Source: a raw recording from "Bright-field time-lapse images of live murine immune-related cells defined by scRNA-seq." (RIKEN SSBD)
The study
The depositors filmed single live mouse cells, then isolated each with an automated cell picker and profiled it by single-cell RNA sequencing, which gave its type. One set covers three cell lines (T cell, leukemia, hematopoietic progenitor), the other primary blood mononuclear cells. This file is from the three-line set, apparently imaged as a mixture (inferred from the file name).

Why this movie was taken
It is one of many single-cell recordings pairing label-free images with a sequencing-based identity; it was not chosen for any event. This cell was assigned to the hematopoietic progenitor line. Greyscale bright field, Nikon Ti2-E, 20x objective, one focal plane. There is no fluorescent marker; brightness is optical contrast and depends on focus. 30 frames, 1 min apart, 0 to 29 min. The field is 32 x 32 µm, enlarged 4x from 100 x 100 pixels (0.08 µm per pixel as shown), so fine detail is limited. The crop appears re-centred on the cell in each frame, so travel cannot be measured and surrounding objects may seem to shift. Any other cell in view is of unknown type. No treatment, stimulus or control is recorded; medium, temperature and substrate are unknown.

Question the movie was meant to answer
What do the shape, outline and internal texture of this cell look like in bright field, and do they change over 29 min?

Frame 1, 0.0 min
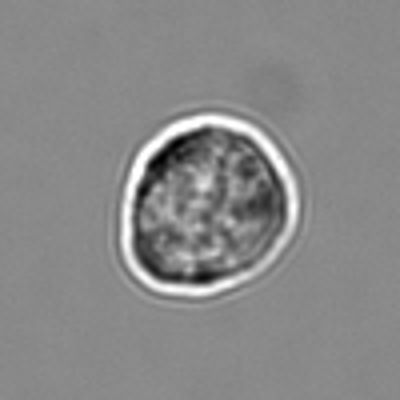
This is a single mouse cell assigned by sequencing to a hematopoietic progenitor line, a proliferating, immature blood-cell type. Such cells typically pack a large nucleus into a thin shell of cytoplasm containing mitochondria, vesicles and ribosomes. Under the plasma membrane, an actomyosin cortex pulls inward against the cytoplasm's pressure, keeping a weakly attached cell nearly round; in other leukocytes, local changes in cortical tension or actin assembly produce blebs, ruffles or a leading edge. Over 29 minutes the recording asks whether this cell holds its form and internal organisation or remodels them, without any applied stimulus on record.

The cell now appears intact and unpolarised. It is about 13 µm across, with a continuous, smooth boundary and no bleb, protrusion or cleavage furrow. Its outline is not a perfect circle: flattened stretches meet at blunt corners, so the cortex is probably under uneven tension or pressing lightly on the substrate. The strong refractile edge fits a thick, rounded cell with its membrane still sealed, though focus also sets that contrast. Inside, the mottled grains probably combine organelles and nuclear texture; no nuclear border can be traced with confidence, so the cell-cycle stage remains open.

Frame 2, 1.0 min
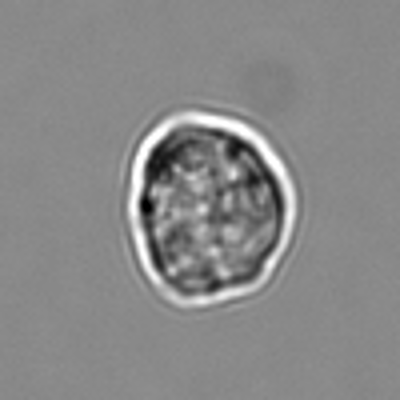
The cell is reshaping its surface within a single minute, so its cortex is not passively holding a fixed form. The body has become slightly longer and narrower, with shallow indentations along one flank and near the opposite lower corner, while the cell's overall size looks about the same. That fits redistribution of the same contents under an actomyosin cortex whose tension varies from place to place, rather than swelling or shrinkage. A weakly attached cell that rolled or tilted would also present a new outline, and one focal plane cannot separate the two.

The interior has rearranged too: few grains can be matched to their earlier positions, and a compact dark spot now sits against the indented flank. Organelle movement, cytoplasm displaced by the deforming cortex, rotation or a small focus change could each contribute. The spot may be a granule or a small membrane fold. The boundary remains continuous, with no bleb or sustained leading edge.

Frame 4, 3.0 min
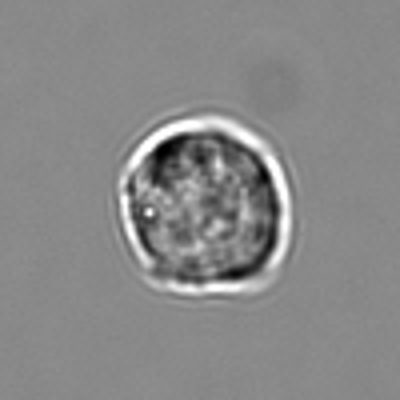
The progenitor's cortex keeps remodelling: the indentations seen at 1 min have gone, and the elongated body has shortened into a rounder form by 3 min. The formerly indented flank now bows outward, with a pale, grainy zone that appeared beneath it by 2 min and widened by 3 min. Cytoplasm has probably flowed into this side as local cortical tension eased, much as in a broad, shallow bulge. The lower end of the formerly elongated body, next to this flank and not across from it, has flattened, and its corners show a softer, fainter edge, perhaps where the surface thins or tilts out of focus. Rolling could contribute to all of this.

Near the bowed flank, the compact dark spot persists through 2 min, but by 3 min a bright dot lies slightly farther inside. If they are the same body, a granule, lipid droplet or vesicle shifting in height could reverse its contrast, making a membrane fold less likely; a newly focused body is equally possible. These reversals within minutes suggest fluctuating tension, without a stable front or rear.

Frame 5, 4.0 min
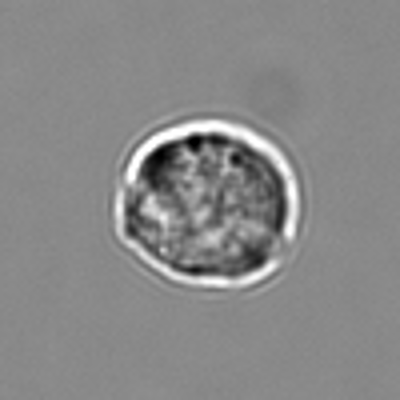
The progenitor's cortex has shifted its shape again: the body is now slightly broader across the bowed flank and shorter in the other direction, at about the same overall size. Contents are therefore probably being redistributed, not gained or lost. The bowed flank has become a blunt shoulder, set off by a small step in the edge and bordered by a newly straightened side. Lower tension or weaker cortex there could let pressurised cytoplasm push out, while neighbouring cortex stays taut. This is still shallower than a typical bleb.

Almost opposite, the refractile edge breaks where grainy cytoplasm reaches the boundary. With no visible loss of contents, a thin or sloping surface is likelier than a ruptured membrane.

The bright dot has gone from its earlier position; a fainter one lies about 3 µm away near the straightened side, and compact dark bodies stand out beneath the far cortex. Transport, cytoplasmic flow, rolling or height changes could explain this, so none can be tracked confidently.

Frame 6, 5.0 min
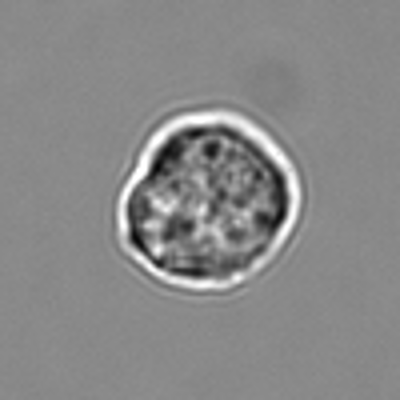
The progenitor has kept its side bulge for another minute while remodelling the cortex around it. The small step beside the shoulder has become a shallow, rounded notch, probably where tauter cortex meets a softer, outward-pushed region. The notch is one-sided, so it gives no sign of a cleavage furrow. Almost opposite, the refractile edge has closed and that side has straightened. With no contents visibly lost, this supports a sloping or thin surface at 4 min rather than a ruptured membrane.

The pale cytoplasm under the shoulder and the bright dot by the straightened side remain close to their earlier positions, making a large roll less likely during this minute. Deeper in, several rounded dark bodies about 1 µm across now stand out. They could be vesicles, granules or dense nuclear regions such as nucleoli. A small height or focus change could reveal them together, so their appearance does not show that new organelles formed.

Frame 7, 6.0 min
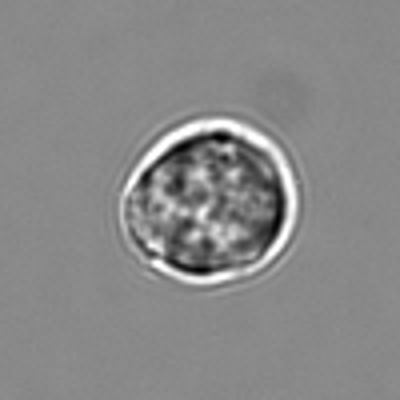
The progenitor has absorbed the notch: the flank above the bulge now runs smoothly into it, so the tension difference there has probably evened out, or cytoplasm has filled the dip. Losing the notch within a minute also argues further against a furrow.

The bulge itself has become a blunt end where grainy cytoplasm reaches a much fainter edge. The strong refractile rim fades on one side and stops at a sharp step on the other, beside the bright patch that was already near this spot. Thin or sloping cytoplasm, perhaps a low bulge under weak cortex, would explain this; a tilt out of focus could contribute. No contents are visibly lost.

The projected area is slightly smaller, possibly because the cell became taller or tilted, so volume loss cannot be inferred. The rounded dark bodies no longer match individually. A bulge kept on one side since 3 min hints at weak asymmetry, not yet a leading edge.

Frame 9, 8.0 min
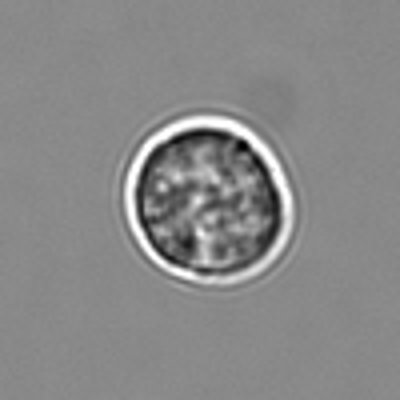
The progenitor has withdrawn its side bulge and rounded up, so the weak asymmetry suggested at 6 min did not become a lasting front. By 7 min a continuous refractile rim had closed around the former bulge, while the nearly opposite side formed a blunt, fainter corner, with a small step in the edge nearby. By 8 min that corner had mostly relaxed, leaving a nearly circular body about 13 µm across. Actomyosin probably rebuilt under the bulge and pulled it in, while pressure briefly pushed out a softer region elsewhere; more even cortical tension would then favour rounding.

The thicker, more uniform rim and softer grains fit a taller, rounder cell, but a focus change could contribute. A pale streak near the step persists from 7 to 8 min, arguing against a large roll in that minute. A compact dark spot now lies under the cortex, but its link to earlier dark bodies is uncertain. Rounding this brief is not evidence of mitosis.

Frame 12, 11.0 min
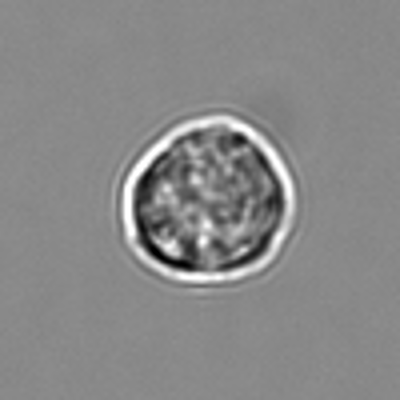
The progenitor's rounding lasted only about a minute before its cortex began pushing out again. By 9 min the refractile rim had thinned and stepped along one lower flank. By 10 min a blunt corner projected there, with a dark line cutting across its base. This resembles a small bleb, in which membrane lifts off and the older cortex remains behind as a line, though a membrane fold would look similar. By 11 min the corner had withdrawn, leaving a slight dent, while a new blunt peak rose on another side between straightened flanks. Local weakening followed by actomyosin repair would fit, with pressure then finding another soft region.

A pale patch near the lower edge and a dark spot beneath the upper cortex stay near the same places throughout. That makes large rolling an unlikely cause and favours real deformation. Overall size is about unchanged; the grains between these landmarks still rearrange, and no stable front or furrow forms.

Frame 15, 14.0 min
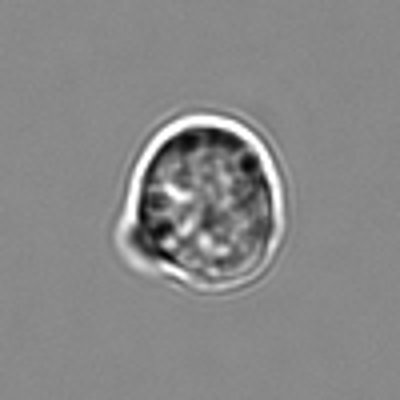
The progenitor has pushed out its clearest bleb so far. By 12 min it had smoothed the peak seen at 11 min; at 13 min a faint, low swelling appeared outside the lower-left rim, and by 14 min it had grown into a rounded protrusion about 4 to 5 µm wide and 1 to 2 µm high. A dark band crosses its base along the body's former outline, and no distinct grains can be seen inside. This fits membrane lifting from the cortex and filling with fluid cytoplasm, although its soft edge, probably above or below focus, could hide organelles.

The body also narrowed between 13 and 14 min, so contraction of its flanks may have raised the pressure that inflated the bleb. A dark, rounded body stays beneath the upper-right cortex, perhaps a vesicle or granule, so a large roll is unlikely. A single bleb without clear shrinkage or fragmentation does not establish apoptosis, and it is too new to count as a lasting front.

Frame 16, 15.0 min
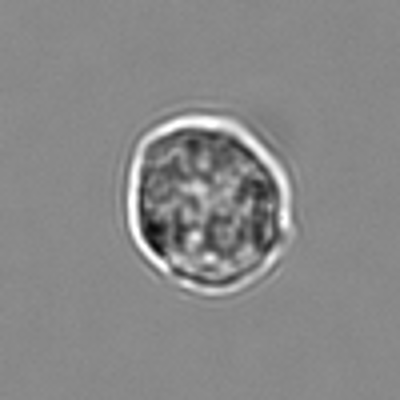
The progenitor has pulled in its clearest bleb within a minute, so that protrusion was a brief cycle and not the start of a front. A smooth, bright rim now runs across the former bleb, and the dark line at its base has gone. In other cells, actin reassembles under a bleb's bare membrane and myosin then draws it back over about this time, which probably happened here. Such a quick, complete recovery argues for a working cortex and weakens an apoptotic reading.

Almost opposite, the rim is now interrupted at a small, faint corner, perhaps a new soft spot where pressure is pushing out. The neighbouring flank has straightened, which suggests tauter cortex beside it, and the body has widened slightly.

The dark rounded body is no longer distinct, and dark clumps lie farther along that flank, so it may have moved or left focus. A dark patch remains inside the former bleb site, but with most grains rearranged, some rolling cannot be excluded.

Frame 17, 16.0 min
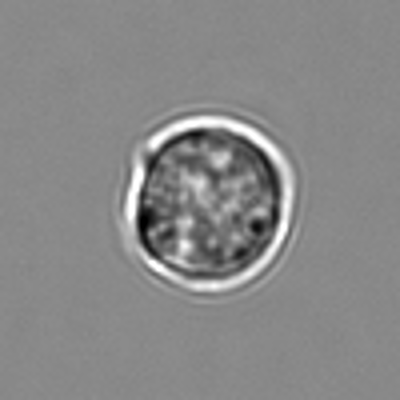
The progenitor has rounded up again, yet its cortex seems to be giving way along a new stretch. The faint corner seen at 15 min is now sealed under a smooth, continuous rim, so that soft spot did not grow into a bleb. Across the cell, the left flank's rim has stepped outward by up to about 1 µm over several micrometres, while a dark line beneath it continues the body's round contour. This fits a low, broad bleb, with membrane lifting from cortex left in place, although a thin fold would look similar. It lies just above the site of the 14 min bleb, perhaps because cortex there is still weak.

The dark patch under the left cortex and several pale patches stay near their earlier places, making a large roll unlikely. A sharp, dark, rounded body about 1 µm wide now stands out near the opposite flank. It is probably a vesicle or granule that condensed out of the earlier dark clumps' blur by moving into focus, rather than a new organelle.

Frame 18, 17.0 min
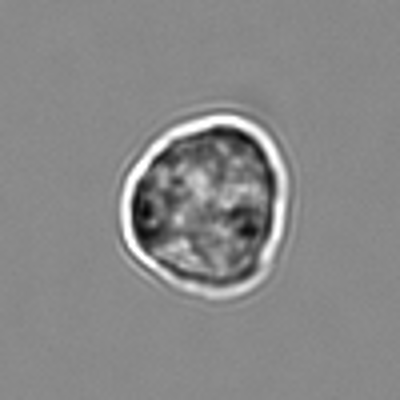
The progenitor has resolved its low left-flank bleb, probably by taking it into the body instead of fully pulling it back. The step and the dark line beneath the raised membrane are gone, and one smooth rim now follows a rounded bulge on that flank. The dark patch that pressed against the old contour now sits slightly inside the new edge, which suggests cytoplasm moved in as fresh cortex formed under the membrane. This differs from the 14 min bleb, which was withdrawn.

The cortex above the bulge has flattened, even dipping slightly, so it is probably tauter. At the opposite lower corner, a small dent and a weaker rim mark the start of a blunt, lower bulge, perhaps the next soft region.

The dark body near the right flank and the pale central patch stay close to their earlier places, favouring real deformation over a large roll. A second dark band beside that body could be a neighbouring organelle coming into focus.

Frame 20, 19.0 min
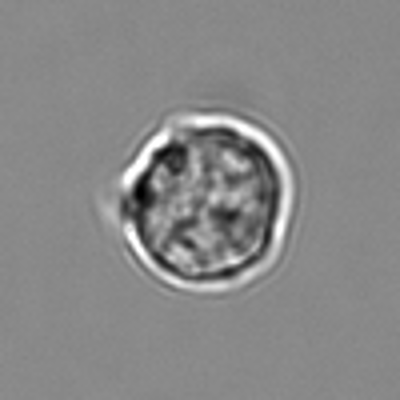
The progenitor's left cortex has given way again, so the repair inferred at 17 min was probably incomplete or short-lived. At 18 min a smooth rim still sealed that flank, while the opposite side pushed out a blunt corner above the 17 min dent; the lower bulge beginning there did not grow. By 19 min the corner has relaxed and the left rim has opened over about 3 µm, with a faint, tapered protrusion extending roughly 2 µm beyond it. Fluid cytoplasm may be filling a new bleb, but its pointed shape also fits a thin, out-of-focus membrane fold or actin-rich projection.

A second, smaller rim break lies farther up, above a dark rounded body, and the straight flank between the breaks suggests taut cortex bordered by two softer spots. The dark patch beneath the left cortex persists throughout, arguing against a large roll. Repeated yielding on this flank since 14 min suggests a local weakness, though opposite-side bulging still argues against fixed polarity.

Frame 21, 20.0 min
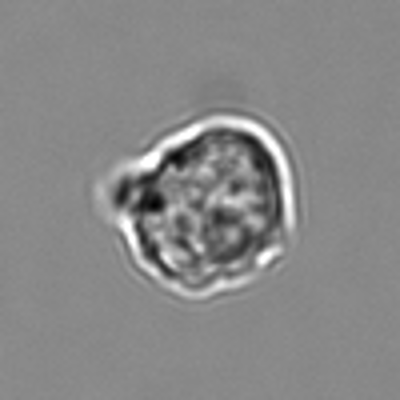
The progenitor is now yielding at two nearly opposite places at once, so its cortex looks uneven without pointing in one direction. On the left, the faint taper from 19 min has become a blunt lobe about 4 µm wide, reaching no farther out but now holding a dark body. Cytoplasm, and possibly an organelle, has probably been pushed into a bleb, making a thin fold or actin spike less likely. The flank above it has drawn slightly inward and its small rim break has closed, consistent with contraction helping to fill the lobe.

On the lower right, the rim has broken beside a short bright segment and the lower edge has become wavy. A dark arc lies over 1 µm inside that edge, perhaps cortex left beneath lifted membrane, although a fold or nuclear border could look similar. The dark patch at the lobe's base and the central dark patch stay nearly in place, favouring deformation over a large roll.

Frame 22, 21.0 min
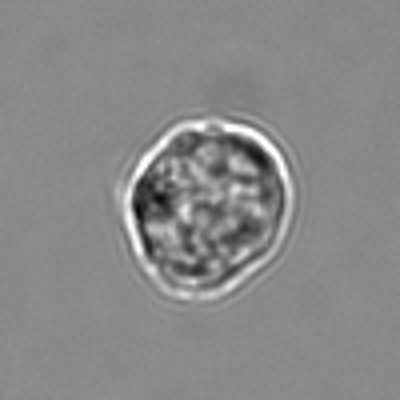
The progenitor has withdrawn its left lobe and resealed the lower-right rim within a minute, so yielding at two places did not lead to lasting protrusions. A continuous rim now crosses the lobe's base, leaving only a faint trace outside that may be a thin, out-of-focus remnant. Dark material is gathered just beneath this rim, as if cytoplasm and the lobe's dark body were drawn back inside. Actin rebuilding under the membrane, followed by myosin contraction, would explain this quick recovery and again argues for a working cortex.

The wavy lower-right edge has become smooth and nearly straight, probably under renewed tension. A dark patch still lies deep to it, so the arc at 20 min may have been internal structure rather than cortex left under lifted membrane.

At the top, the rim is interrupted by a rounded bead about 1 µm wide, possibly a tiny bleb or fold. The finer grains have rearranged, so some rotation remains possible.

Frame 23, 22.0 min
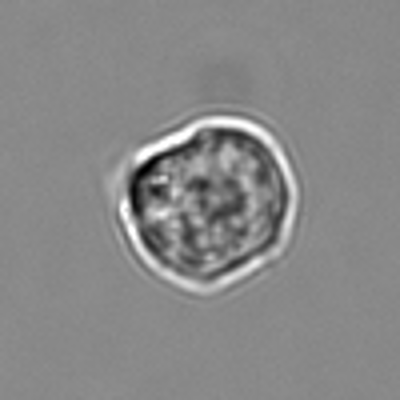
The progenitor's left cortex has yielded again within a minute of resealing. The rim is open over roughly 3 to 4 µm at the upper-left corner, and a faint, blunt protrusion reaches 1 to 2 µm beyond it, close to the site of the 20 min lobe. A dark crescent continues the body contour across its base, perhaps cortex left beneath lifted membrane, although an out-of-focus fold could look similar. The faint trace outside this flank at 21 min may therefore have been a lobe not fully withdrawn, or this one starting, rather than an inert remnant.

The flank above has flattened and dips slightly toward the top, so contraction there probably helped push cytoplasm into the neighbouring soft spot. The lower-right side is also straight, ending in two blunt corners. The bead at the top has gone, leaving a small inner notch.

A dark patch just inside the left cortex lies near its earlier place, but almost none of the other grains can be matched to those of a minute before, so this one landmark cannot exclude a roll or a change of height. Return of bulging to this flank fits local weakness, but no stable front has formed.

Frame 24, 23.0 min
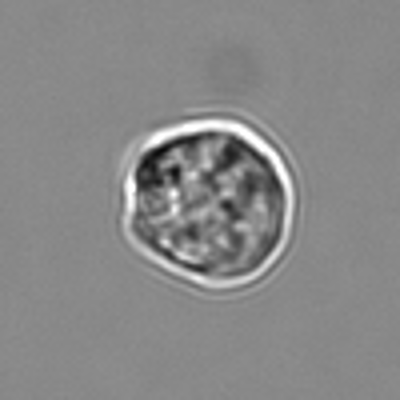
The progenitor has partly drawn in its upper-left bleb, but this patch of cortex has not fully resealed. A faint, low lobe about 1 µm high still lies outside the upper-left corner, where the bright rim thins away. Dark, clumped material now fills the cytoplasm under that corner, perhaps contents drawn back from the lobe. Actin may be rebuilding beneath the membrane, but the recovery is less complete than after the 14 min bleb. The left flank just below has straightened and dips slightly, suggesting taut cortex where it had often yielded.

The cell has also turned. Its internal grains match those of a minute earlier best after a clockwise turn of about 20 degrees, and the cortex-side dark material has moved up the flank with the lobe. This partial roll can carry the soft spot to a new position without a new one forming. It is too small to explain the whole change of outline: the dented upper-left flank and straight lower-right side have rounded out, while the lower-left and upper-right sides have flattened, at about the same overall size. Redistributed contraction probably accounts for the rest. No front or furrow has formed.

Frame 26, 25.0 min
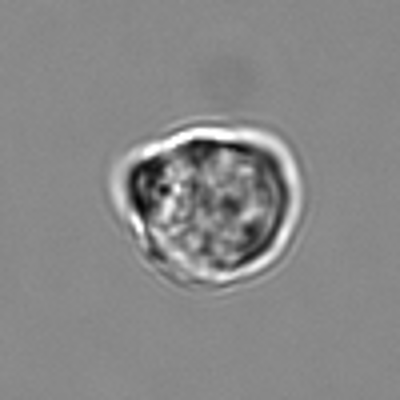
The progenitor yields at several places while its upper-left lobe lives on. By 24 min it had raised a peaked bleb at the top, about 3 µm wide and 1 µm high, where a bead appeared at 21 min, and by 25 min it had withdrawn it. The faint lobe at the upper-left corner still lay outside a gap in the rim at 24 min; by 25 min it had swelled into a broad bulge under a closed but dimmer rim. The flank above dips, while the body lengthens sideways and shortens the other way. Contraction of this flank probably drove cytoplasm into a patch that had not fully resealed.

The cell also turned: its grains match best after a counterclockwise turn of about 20 degrees, roughly undoing the turn at 23 min. The dark granule under the corner swung down the flank with them and moved less than 0.5 µm farther from the central dark patch, so its path reflects rotation and is no evidence of flow into the bulge.

On the lower left, a faint low swelling about 4 to 5 µm wide lies outside the body's bright contour, close to the 14 min bleb site. Membrane has probably separated from cortex again, although an out-of-focus fold could look similar. Yielding so soon suggests the tautness inferred here at 23 min was brief.

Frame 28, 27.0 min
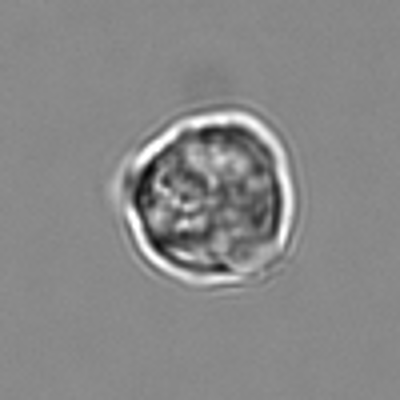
The progenitor has swelled and then shrunk its left-hand lobe, while a new soft spot opens nearly opposite. By 26 min the corner bulge had become a distinct bleb about 5 µm wide and 2 to 3 µm high. The body rounded up beside it, and a dark line across the base continued the body's contour, probably cortex contracting or re-forming there while cytoplasm filled the lobe. The bleb held dark material, but the nearby dark granule stayed inside the base line, so it was not carried out. By 27 min the lobe is much smaller but not withdrawn: the rim is still open over 3 to 4 µm, with a low lobe and some dark content outside it. Actomyosin may have pulled part of it back, leaving this patch of cortex unsealed.

The lower-left swelling was smoothed into a continuous rim by 26 min. At 27 min the right flank straightens, and below it the rim breaks over about 4 µm where pale cytoplasm reaches a faint edge, perhaps a new low bleb or a sloping surface. A dark granule remains near the left cortex, but the finer grains match only weakly between 26 and 27 min, so some rolling is possible. Yielding at opposite sides still gives no lasting front.

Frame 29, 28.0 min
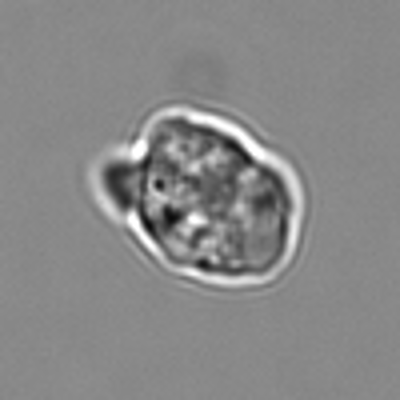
The progenitor has pushed out its largest bleb so far, re-inflating the left lobe that was still partly open at 27 min. A rounded lobe about 5 µm wide now reaches 3 to 4 µm beyond a dark line that continues the body's contour, probably cortex left behind or rebuilt across the base. The lobe seems to be one soft patch that fills and partly empties, not a fresh bleb at an intact site. It holds diffuse dark material, while the compact granule stays inside the line, so large organelles may be held back as fluid passes.

The body has narrowed between flattened lower-left and upper-right flanks, the latter dipping inward. Contraction there probably raised the pressure behind this lobe and the smooth new shoulder above it. Opposite, the lower-right break has sealed around a rounded bulge of pale, nearly grain-free cytoplasm, which supports the low bleb suspected at 27 min and shows that it was still out a minute later.

The granule's near-constant position argues against a large roll. Opposed bulges still do not establish a front.

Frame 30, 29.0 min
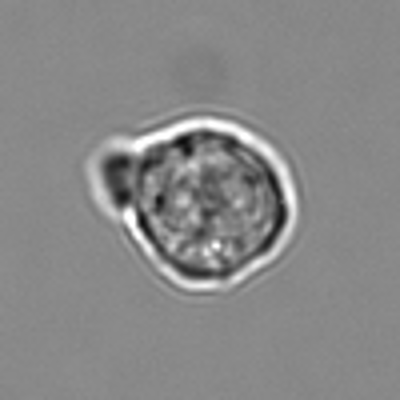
The progenitor ends the recording with its large left bleb still out, its reach nearly unchanged, while the rest of its cortex has evened out. Inflation has probably stalled as body tension relaxed. The dip in the upper-right flank has filled, the upper-left shoulder has flattened, and the body is rounder. The lower-right bulge has given way to a straight flank, so that side recovered within a minute while the left side did not.

The bleb's diffuse dark contents now form two clumps near its ends, perhaps cytoplasm condensing, small organelles entering or a focus change. A fainter base line still separates lobe from body, so old or rebuilt cortex may partly remain. A dark granule stays inside it, but its shift of over 1 µm makes its identity uncertain, and rotation remains possible.

Over 29 minutes the cell repeatedly blebbed and repaired without visible fragmentation or division. From 22 min onward a left lobe has shrunk and swelled without vanishing from any frame. That is longer than a usual bleb cycle, in which growth takes 10 to 30 s and retraction 1 to 2 min (PMC4632591). It fits a patch of cortex that stays weak, or a cell beginning to polarise; whether this last bleb retracts is unknown.

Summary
This hematopoietic progenitor behaves like a pressurised cell inside a contractile cortex: where the cortex softens, cytoplasm or membrane pushes out, and repair flattens the surface again. Actin and myosin are unlabelled here, so their roles are inferred from blebbing in other cells. The cell began nearly round, about 13 µm across. It raised shallow bulges from 3 to 6 min, rounded up briefly at 8 min, and formed a small bleb-like corner at 10 min. A clear lower-left bleb rose by 14 min and was gone by 15 min. At 16 min a low left-flank bleb opened, then apparently merged into the body. A left lobe grew at 19–20 min and had nearly gone at 21 min. From 22 min one was present in every frame: low at 22–24 min, swelling at 25–26 min, smaller at 27 min and largest, reaching 3 to 4 µm, at 28–29 min. Briefer bulges appeared elsewhere. The cell did not visibly divide, fragment or form a stable leading edge.

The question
The movie answers this partly. Shape and outline are answered clearly: the cell stays a compact, roughly 13 µm body, but its edge changes between smooth, angular and blebbed within a minute. The frames at 0, 6, 16, 22 and 29 min show this range, and 14–15 min shows a bleb rise and disappear. Internal texture is mottled throughout and its grains rearrange. Part of this is the whole cell turning: grains match best after about 20 degrees clockwise from 22 to 23 min and about 20 degrees back from 24 to 25 min. In other minutes, such as 21 to 22 min, they cannot be matched, so organelle movement, rolling and focus change cannot be separated. No nuclear border can be traced reliably, and projected area cannot give volume. Of three other progenitor cells from the same set, one stayed smooth, one raised modest lobes and one was strongly lobed, so this behaviour is neither unique to this cell nor shown by all.

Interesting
1. Protrusions recur on the left side, at 14, 16, 19–20 and 22–29 min. This could mark a locally weak cortex or early polarity, but another progenitor and a leukemia cell from the same set carried lobes mainly on the same side of the field. A shared outside cue, such as fluid flow, tilt or oblique light, could therefore contribute. A faint out-of-focus body also shifts about 6 µm toward the lobe side relative to this cell, mostly after 8 min. If that body is fixed, the cell moved away from its lobe, which would then trail like a rear. I am confident of the recurrence, and not of its cause. Turning the dish or stopping flow, with fixed beads and labelled actin, myosin and ezrin, would test it.

2. Protrusions become larger late, and the last left lobe outlasts the 1 to 2 min retraction usual for blebs (PMC4632591). This could reflect rising contractility, slower repair, handling or light stress, or early injury. The leukemia cell kept a lobe throughout its recording, so persistence alone need not mean dying. Confidence is low from one cell. Longer filming at different light doses, with annexin V and a viability dye, plus ROCK or myosin inhibition, would separate these.

3. A dark line remains across the bleb base at 28–29 min, with dark material in the lobe and a granule inside the line. Old or rebuilt cortex may filter large organelles. I am fairly sure of the line, but not of its identity. Confocal imaging of membrane, actin and mitochondria would test it.

